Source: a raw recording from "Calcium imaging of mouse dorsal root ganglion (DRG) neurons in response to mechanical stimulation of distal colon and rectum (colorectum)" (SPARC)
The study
The authors record dorsal root ganglia (DRG) still connected to the mouse colorectum ex vivo, to characterise how colorectal sensory neurons respond to mechanical and chemical stimuli and where they lie in thoracolumbar and lumbosacral ganglia.

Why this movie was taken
It is one of many recordings in the collection. It shows the S1 DRG of mouse 20200108 (male, 14.5 weeks, saline group). VGLUT2 sensory neurons express GCaMP6f (brighter when calcium rises). The stimulus, read from the file name, is mucosal shear: fluid flow along the colorectal lining (20-30 ml/min in the record). Onset times are not recorded. Only a small share of the neurons serve the colon. Top: widefield fluorescence, reduced in size. Bottom: the aligned field, each spot's rise over baseline relative to its surroundings (black none, white 4%), lightly smoothed in space and time; it hides field-wide changes, and focus shifts, movement or debris can light it up. Rings or crescents when tissue shifts are probably dust. 172 frames cover 0 to 39.9 s, one in 14 of 2400, so brief events can be missed. Scale is not recorded.

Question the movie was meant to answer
Do any neurons in this ganglion change calcium during the shear recording, and if so where and when?

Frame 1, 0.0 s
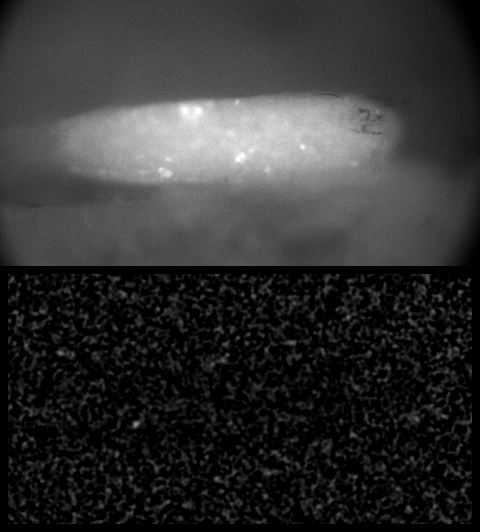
The S1 dorsal root ganglion houses the cell bodies of sensory neurons whose axons reach the periphery on one side and the spinal cord on the other. The few that serve the colorectum end in its wall, where mechanically gated channels can turn deformation into spikes. In sensory neurons generally, spikes reaching the soma open voltage-gated calcium channels; GCaMP6f reports that entry with a fast rise. In DRG somata of this kind of preparation it usually returns to baseline within 1-2 s, and signals begin to sum above about 0.5 spikes per second [PMC6513768], so repeated firing would build a longer plateau. Mucosal shear asks which neurons detect fluid moving over the lining, probably a weaker stimulus than stretch, so few responders would be unsurprising.

For now the ganglion looks largely quiet. Its VGLUT2 neurons give a diffuse resting glow, blurred together by out-of-focus cells, and a handful of brighter bodies stand out, mostly near its margins. Their brightness may mean strong reporter expression, high resting calcium or a shallow position, and is not itself evidence of firing. Against the noise in the change map, one compact spot inside the ganglion, near its lower margin toward the tapered end, is slightly raised. It could be a neuron with early or ongoing activity, but a single frame cannot separate that from noise or movement, nor show whether flow has begun.

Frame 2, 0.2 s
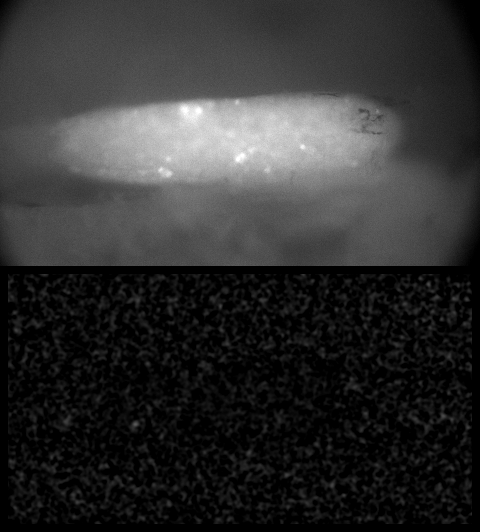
The ganglion stays essentially at rest over this fifth of a second. No neuron switches on, and the brighter cell bodies keep their resting glow, which fits the view that they are strong expressors or shallow cells rather than firing ones.

The compact spot near the lower margin toward the tapered end is still there but fainter, in the same place while the speckle around it has rearranged. That makes pure noise a little less likely, although the smoothing in time could carry one fluctuation across both frames. It does not sit on one of the brightest bodies, so if it is a neuron, it is probably a dimmer one whose calcium is falling after activity before the recording began; GCaMP6f would fade over about this time. A slight focus or tissue shift could look the same. With no new riser, nothing yet points to a shear response, and flow may not have started.

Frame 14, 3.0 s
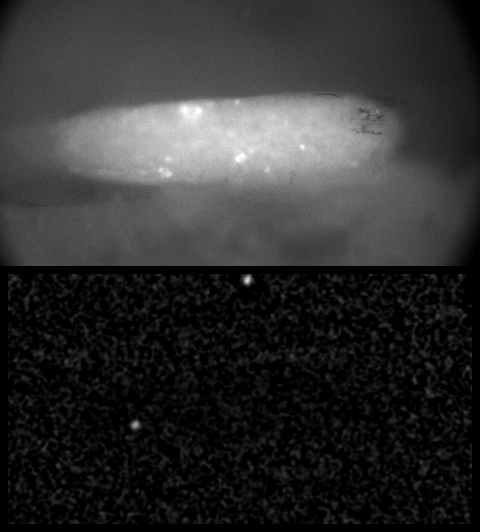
One neuron in the ganglion now looks genuinely active, firing in separate bouts rather than holding a sustained discharge. The compact spot near the lower margin, toward the tapered end, fades into the background by 0.7 s, returns at 1.2 to 1.4 s, is lost between about 1.9 and 2.6 s, then reappears by 2.8 s and is stronger than before at 3.0 s. A rise within half a second and a fall nearly as quick fit GCaMP6f reporting calcium entry during single spikes or short bursts, with the soma clearing it in between. Movement is less likely now, because brighter bodies nearby do not light up with it. Since the activity was there from the start, it is probably spontaneous; with no flow onset known, a shear response cannot be ruled out.

The other new bright spot lies outside the ganglion and drifts inward from the field edge, so it is probably floating debris. The remaining neurons stay quiet.

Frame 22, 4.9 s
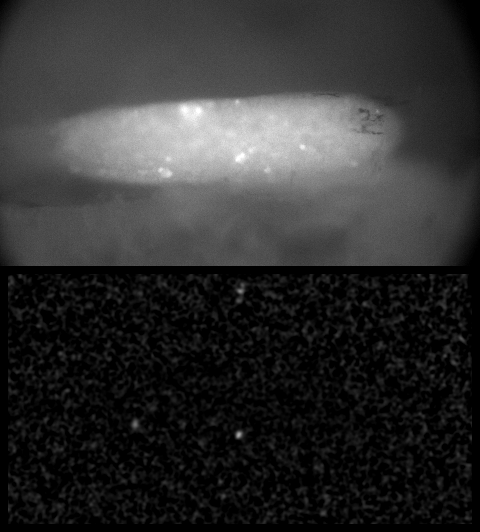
A second neuron probably switches on here while the first carries on. The newcomer lies at mid-length near the lower margin, just beside the brightest pair of cell bodies rather than on it. It is near background at 4.2 s, lit by 4.7 s and slightly brighter at 4.9 s. A rise within half a second that does not fall straight away fits calcium entering during several spikes rather than one. A small shift at the edge of a bright body could mimic this, but the bright bodies themselves stay dark, so a local calcium rise is the better reading.

The first neuron holds its signal until about 4.0 s, dips at 4.2 to 4.4 s and has partly recovered by 4.9 s. Calcium held up for a second or more, then a quick dip and return, fits a longer run of spikes with a short pause rather than one burst dying away. Its dip comes just as the second cell rises, which gives no sign of a shared trigger; whether shear drives the second remains open. The spot outside the ganglion keeps drifting and breaks up, supporting debris.

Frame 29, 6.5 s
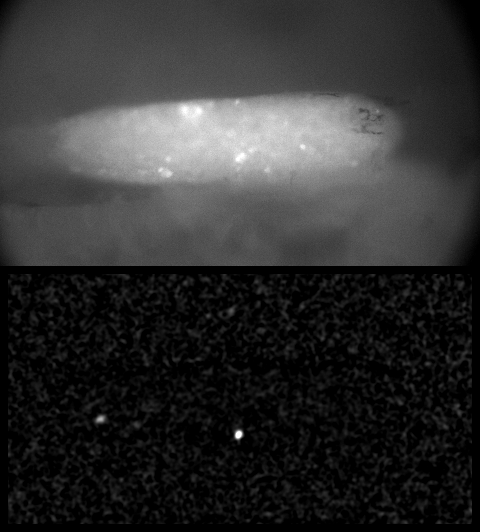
The second neuron, at mid-length, moves from weak activity into much stronger firing. Its calcium dips slightly by 5.4 s, climbs from 5.6 s, and by 6.1 s reaches the top of the map's range, where it stays through 6.5 s. GCaMP6f would fade noticeably over that time without fresh calcium entry, so repeated spikes are probably outpacing clearance. The neighbouring bright bodies remain dark, which further weakens the movement explanation.

A third cell, probably a neuron, joins in closer to the tapered end. It emerges at about 5.1 to 5.4 s and strengthens through 6.5 s, a slow build that suggests spikes adding up. It matches no bright body, so it may be deep or a weak expressor. A fainter spot between the first and second neurons shows only from about 4.9 to 5.8 s and could be a fourth cell firing a few spikes. The first neuron holds its signal until about 6.1 s, then nearly returns to background.

This staggered recruitment, with new cells starting within about a second of each other, could reflect shear reaching endings with different thresholds or locations, but spontaneous firing remains possible because flow onset is unknown.

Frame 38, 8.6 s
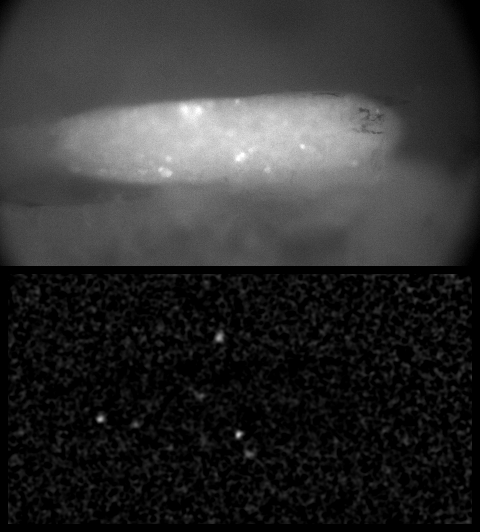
The second neuron, at mid-length, is coming off its strongest discharge. Its signal stays at the map's ceiling until 7.9 s, then shrinks and dims by 8.6 s. Nearly two seconds at or above the ceiling implies continued spiking; the fall probably means firing has slowed enough for clearance to overtake calcium entry. The third neuron, nearer the tapered end, behaves differently: it peaks near 7.2 s and then eases without switching off, probably firing at a lower sustained rate. The first returns weakly at 7.9 s after a quiet gap, continuing its intermittent pattern.

A faint patch emerges at the lower margin beside the second neuron from 7.9 s, and a weaker streak in the ganglion's interior by 8.4 s. Their irregular shapes make tissue movement or debris as plausible as new firing. The patch drifting toward the ganglion from outside is probably debris. The three neurons' separate time courses still do not reveal a common shear onset.

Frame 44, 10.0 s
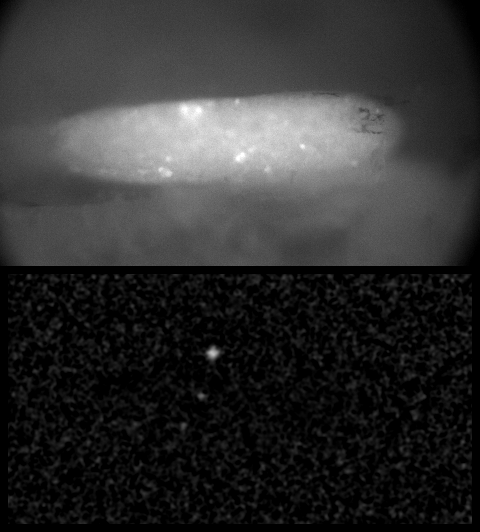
The ganglion's main bout of firing is ending as its active neurons quieten, each on its own course. The second neuron, at mid-length, loses most of its signal between 8.6 and 9.1 s and is close to background by about 9.6 s. That smooth decline suggests firing stopped or became sparse, letting the soma clear calcium. The patch beside it fades in parallel, so it may have been a linked optical or movement effect, or a neighbouring cell.

The third and first neurons dim by 9.1 s, recover around 9.6 s, then sink to near background by 10.0 s. This probably reflects a few further spikes in each. A weak fourth spot, between the first and second neurons, is faintly lit from 9.1 to 10.0 s while the second fades, consistent with a cell firing at a low rate.

The interior streak has become compact and keeps brightening, making a low-activity neuron more plausible; the tissue has been creeping very slightly since about 7 s, so movement is not excluded. The strongest remaining signal drifts steadily toward the upper margin from outside the ganglion; a fixed soma would not travel, so it is probably debris. Without flow timing, adaptation to shear and the end of spontaneous bursts remain indistinguishable.

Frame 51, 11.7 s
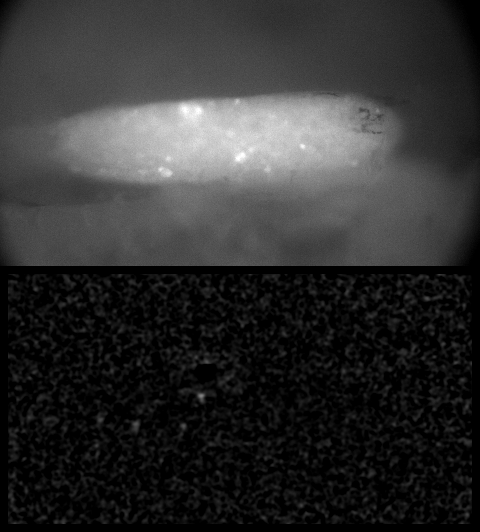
Two neurons toward the tapered end become active again, so the lull at 10.0 s was a pause. The third neuron, the one nearest the tapered end, lights by 10.7 s, peaks at about 11.0 s and has nearly faded by 11.7 s, a brief bout that fits a short burst followed by calcium clearance. The first neuron, closer to mid-length, flickers faintly at first and becomes clearer from 11.4 s, suggesting sparse spiking. Their different timing fits independent firing better than a shared focus change. The second neuron stays quiet.

The interior spot and a weaker one below it hold their places. The lower one is at the fourth cell's site and stays raised throughout, consistent with low-rate activity, though neither shows a clear transient. The interior spot was already climbing before the drifting object reached the upper margin, so shading by that object, which now shows as a dark patch and is probably debris, does not explain it all. Nothing yet ties the firing to shear.

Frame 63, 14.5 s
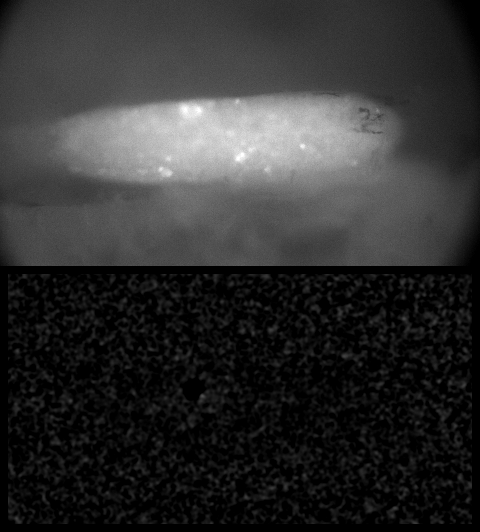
The ganglion's low-rate activity peaks near 12.1 s and then subsides. The first neuron and the fourth cell, below the interior spot, are both bright at 12.1 s; the first is lost by about 12.8 s and the fourth by 13.1 s. That is about the time a soma would need to clear calcium after a few spikes, so the fourth spot now looks more like a neuron. The second neuron gives a brief pulse from about 12.1 to 12.6 s, probably a few spikes after its long silence. The third neuron, nearest the tapered end, gives one isolated pulse peaking at 14.0 s and fading by 14.5 s.

The interior spot stays fixed while the dark patch, probably debris, drifts toward it, which favours a cell body. However, the patch's rim also lights up elsewhere, and the spot's slow fade by 14.5 s could be shading rather than reduced firing. Near-coincidence of three cells around 12.1 s hints at a shared trigger, but without flow timing it cannot establish a shear response.

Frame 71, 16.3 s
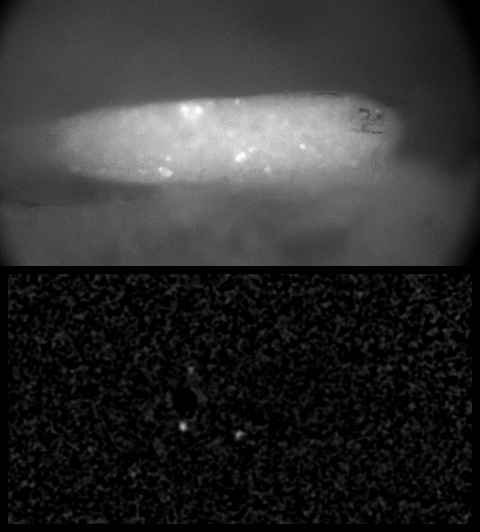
Two neurons switch back on together after the lull. The fourth cell, below the interior spot, rises faintly from 15.4 s and strengthens through 16.3 s. The second, at mid-length beside the brightest pair, flickers at about 14.7 s and climbs from 15.6 s. A rise lasting most of a second, with no fall between samples, fits several spikes adding calcium faster than the somata clear it.

The debris shadow is close to the fourth cell and has spread, so its rim could exaggerate that signal. But the cell's own fluorescence rises by several per cent while its surroundings hardly change, and the second neuron lies well clear of the shadow. The interior spot dims gradually as the shadow passes, probably shaded or falling silent. A weaker glow near the bright pair at the upper margin is more likely movement or shadow than activity, because the whole upper margin has brightened slightly as the tissue crept.

These two cells were not active together earlier: the fourth was dark while the second fired hardest at 6 to 8 s. Their near-coincidence now could be a shared mechanical drive, but coincident spontaneous bursts would look the same.

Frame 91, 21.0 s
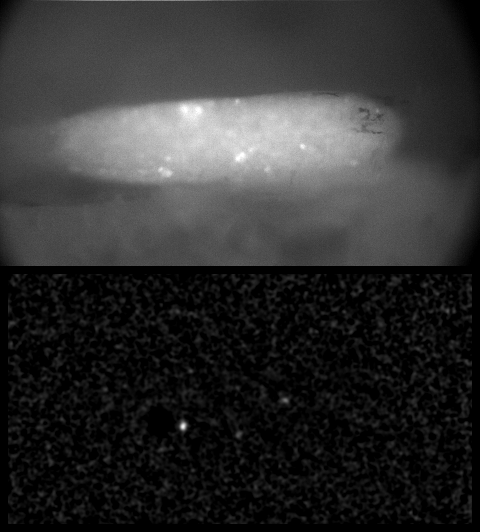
The fourth cell becomes the ganglion's dominant active neuron and decouples from the second. Both dip at about 17.0 to 17.3 s and return by 18.0 s, but the fourth then strengthens from 18.2 s and stays near its highest level through 21.0 s. The second fires moderately until about 19.4 s, nearly disappears by 20.5 s and is faint again at 21.0 s. A signal elevated for over two seconds outlasts a single GCaMP6f transient, so the fourth cell is probably firing repeatedly while the second fires in shorter, sparser bouts. The third neuron, nearest the tapered end, adds a brief weak pulse at about 19.1 s.

The debris shadow slides past the fourth cell toward the tapered end and may slightly inflate its rise by darkening its surroundings. Yet the cell's own fluorescence is up by about 4-5%, its surroundings by less than 1% either way, and it stays bright as the shadow begins to clear it, favouring real calcium entry. The glow at the upper margin weakens unevenly and remains unconvincing as a neuron.

A new spot appears in the interior toward the blunt end from about 20.5 s, possibly another neuron starting to fire. The shared dip near 17 s hints at common drive, but the later divergence argues against one simple shear response.

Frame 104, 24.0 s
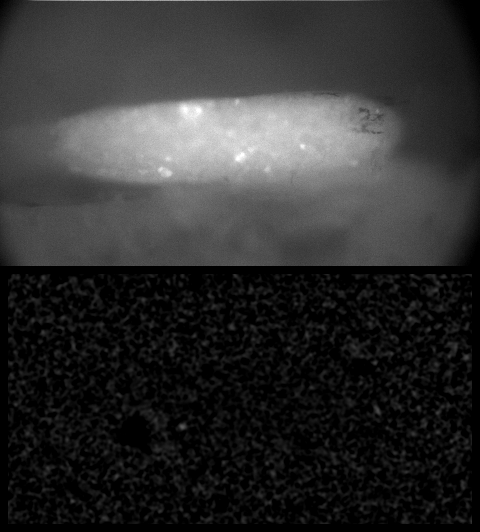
The fourth cell ends its long discharge, leaving the ganglion almost silent. Its signal stays high through about 22.4 s, eases from 22.9 s and is only faint by 24.0 s. Calcium held up for over a second beyond the last note means continued spiking; the decline over about 1.5 s suggests firing tapered and then stopped, letting the soma clear its calcium. The shadow keeps drifting away toward the tapered end, so some of the fall may be lost exaggeration, but the signal held for a while as it withdrew.

The second neuron and the interior cell toward the blunt end fade within about a second, by 21.9 and 22.4 s. Both fit a brief burst followed by clearance, making the interior spot a plausible, weakly active neuron. A faint fixed spot appears near the dark strands at the blunt end from about 22.6 s, where slight tissue movement could produce it.

The cells stop separately, which gives no clear sign of a shared end to flow.

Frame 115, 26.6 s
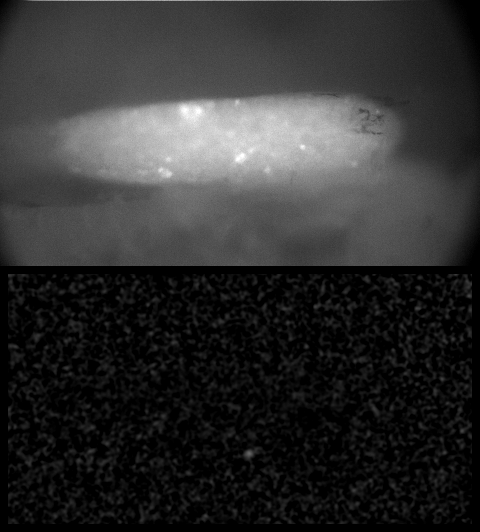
The ganglion falls almost silent, with one weak, uncertain signal at its lower margin by the end. The fourth cell keeps a small residual signal through 24.7 s and is barely above background by 25.0 s. That slow tail fits a soma clearing the last calcium of its long discharge, perhaps with a few late spikes.

At 26.4 to 26.6 s a compact spot appears at the lower edge of the ganglion at mid-length, where the faint patch lay beside the second neuron at about 8 s; the second neuron itself stays dark. It could be a cell firing a short burst, but a signal right at the tissue edge is also where movement would show. The faint blunt-end spot persists to about 26.4 s with no clear transient, so it remains unconvincing as a neuron.

Both shadows vanish between 25.9 and 26.1 s, and the tissue makes a small abrupt step at the same moment. Debris leaving both places at once would be a coincidence, so a disturbance of the bath is likely, perhaps from a change in flow, though nothing recorded shows that. No neuron switches on strongly at that step; only the edge spot and a barely detectable rise at the third neuron's site lie close to it in time.

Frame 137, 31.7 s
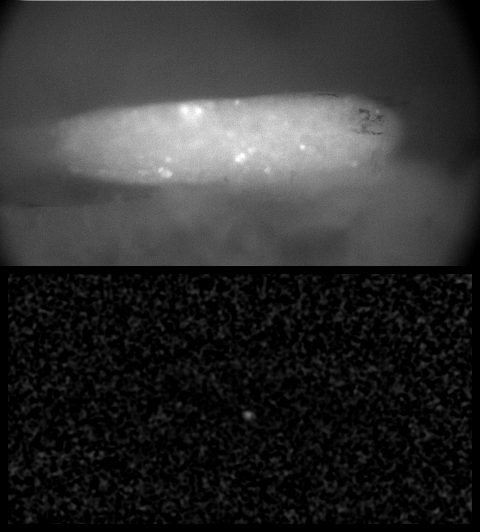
The ganglion remains in its low-activity state, with weak, separate signals at mid-length until one cell clearly rises at the end. The spot at the lower edge falls to near background by 27.3 s, hovers weakly to about 28.5 s, is absent at 29.2 s, returns weakly at about 30.1 s and is gone by 31.0 s. Quick losses and returns at the same place fit a few spikes each time, but its position at the tissue edge leaves slight movement possible. Another faint spot, inside the ganglion between the fourth cell and the bright pair, shows only around 30.3 to 30.8 s.

From 31.5 s a different cell, deeper inside the ganglion beside the bright pair, becomes active. It is not evident at 31.3 s and is clear at 31.7 s, so its calcium rose within half a second, probably through a short run of spikes. It lies deeper than the second neuron and showed no activity before, so this is a newly recruited cell. The neighbouring bright bodies do not light with it, favouring local calcium entry over movement. Such sparse, alternating activity looks more like spontaneous firing than a shared shear response, but weak recruitment remains possible.

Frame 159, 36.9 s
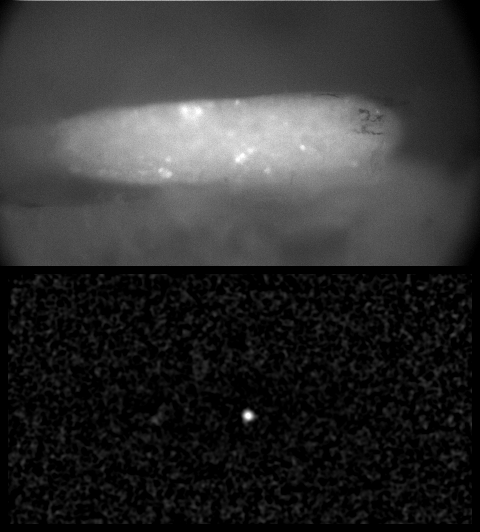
One mid-length neuron now enters the longest activity seen so far, so the rise at 31.7 s was the start of a sustained discharge, not the short burst I suggested. Its calcium climbs steeply, reaches the map's ceiling by 32.9 s and stays near it through 36.9 s. In the fluorescence itself the cell is about 8% above baseline at 34.5 s, sags to about 5% at 36.4 s and starts to recover by 36.9 s. Such a plateau far outlasts GCaMP6f's decay, so repeated spikes are probably renewing calcium entry, and the sag suggests the firing rate slackened for a second or two. The cell sits on or beside a moderately bright body next to the brightest pair; a small local shift could mimic a step, but the other bright bodies stay dark.

Toward the tapered end, a broad faint patch recurs between the first neuron and the fourth cell. It matches neither cell and has no clear transient, so it is doubtful as a neuron.

A slowly adapting mechanosensitive ending under flow could produce this plateau, making this cell the best candidate for a sustained shear response. It was silent for the first 31 s, but the unknown flow onset keeps spontaneous firing possible.

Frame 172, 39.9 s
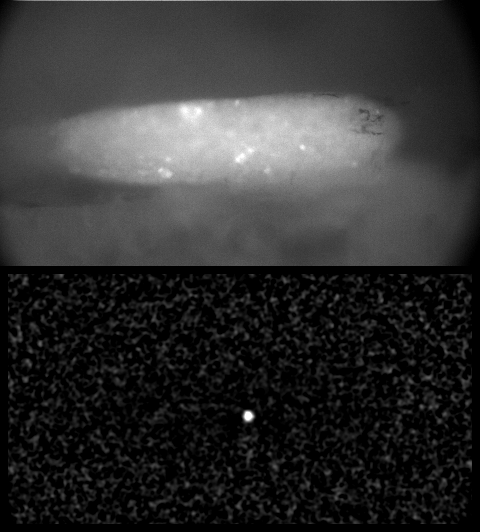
The mid-length neuron keeps discharging to the end of the recording, without lasting adaptation. Its signal recovers from the sag at 36.4 s to about 8% above baseline by 37.6 s and holds there to 39.9 s, matching its earlier peak; it has been at or near the map's ceiling for about 7 s. Continued spiking is the best explanation, its rate slackening once and picking up again. A lasting local shift is less likely because the adjoining bright bodies stay dark.

The broad faint patch toward the tapered end persists, is clearest near 38.3 s and fades toward 39.9 s. It matches none of the cells that fired earlier and could be tissue movement.

Overall, a few neurons here do change calcium: intermittent bouts in the first cell from the start, strong discharges in the second and third around 6 to 8 s, a long discharge in the fourth from about 18 to 23 s, and this final plateau in a fifth. The plateau is the best candidate for a sustained shear response, but without flow timing or repeated trials, ongoing spontaneous firing explains it equally well.

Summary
Sensory neurons in this ganglion send axons to the periphery, and spikes reaching the soma let in calcium that GCaMP6f reports. Most stay quiet; five cells at fixed places are convincingly active. The first, near the lower margin toward the tapered end, fires intermittent bouts from 0.0 s to about 12.5 s. The second, at mid-length beside the brightest pair of bodies, discharges strongly at about 6-8 s (about 9% above baseline), quietens by 9.6 s and fires weaker bouts from about 12 to 21 s. The third, nearest the tapered end, peaks at 7.2 s and gives brief pulses near 11.0, 14.0 and 19.1 s. The fourth, between the first and second, flickers early and has a long discharge from about 18 to 23 s. The fifth, deeper at mid-length, is silent until 31.5 s, reaches the map's ceiling by 32.9 s and holds near it to 39.9 s, with one sag at 36.4 s, probably through repeated spiking.

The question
Yes, at least five neurons change calcium, but the movie only partly answers the question because it cannot link them to shear. All five rise in the fluorescence itself, by about 4-9%, while the bright resting bodies stay within about 2%. The same five sites also fire in a recording from the same focal plane that was probably graded distension, so they are stable neurons rather than noise or debris. The fourth cell's discharge survives the drifting shadow that passed it. Spots in the interior, at the lower edge and at the blunt end remain uncertain. Activity begins at 0.0 s, onsets are mostly staggered and flow timing is unknown. An abrupt tissue step at 25.9-26.1 s could mark a disturbance of the bath, but no strong discharge starts with it. Spontaneous firing therefore remains possible; the final plateau is the best candidate for a sustained shear response.

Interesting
1. Timing differs between stimuli. In the probable distension recording, the first, third and fifth cells rise within about half a second of each other near 23 s, just after the tissue moves, as a shared trigger would predict. Here the closest grouping is the second, third and fourth within about a second near 5 s, and the fifth starts 26 s later. In earlier work on this preparation, S1 colorectal neurons fell into mucosal and muscular classes, with none answering both shear and distension [PMC6513768]. If these cells truly respond to distension, their firing here may be spontaneous or driven by wall movement. I am fairly sure of the timing, less of the cause. Repeated trials with recorded flow and pressure would decide.

2. The final cell holds about 8% above baseline for most of 7 s, sagging to 5% and recovering, whereas others fire briefer bouts. It could be a slowly adapting mechanoreceptor or a tonically firing cell. I am confident of the plateau but not its cause. Switching flow on and off, then blocking colorectal nerve conduction, would separate these.

3. Resting brightness predicts activity poorly: the brightest bodies never respond, while cells with no bright resting body do. Bright cells may express more reporter, lie shallow, serve another organ, or be calcium-loaded and damaged. I am fairly sure of the mismatch. Retrograde colon labelling, a viability dye and a final depolarising stimulus would show which can respond.

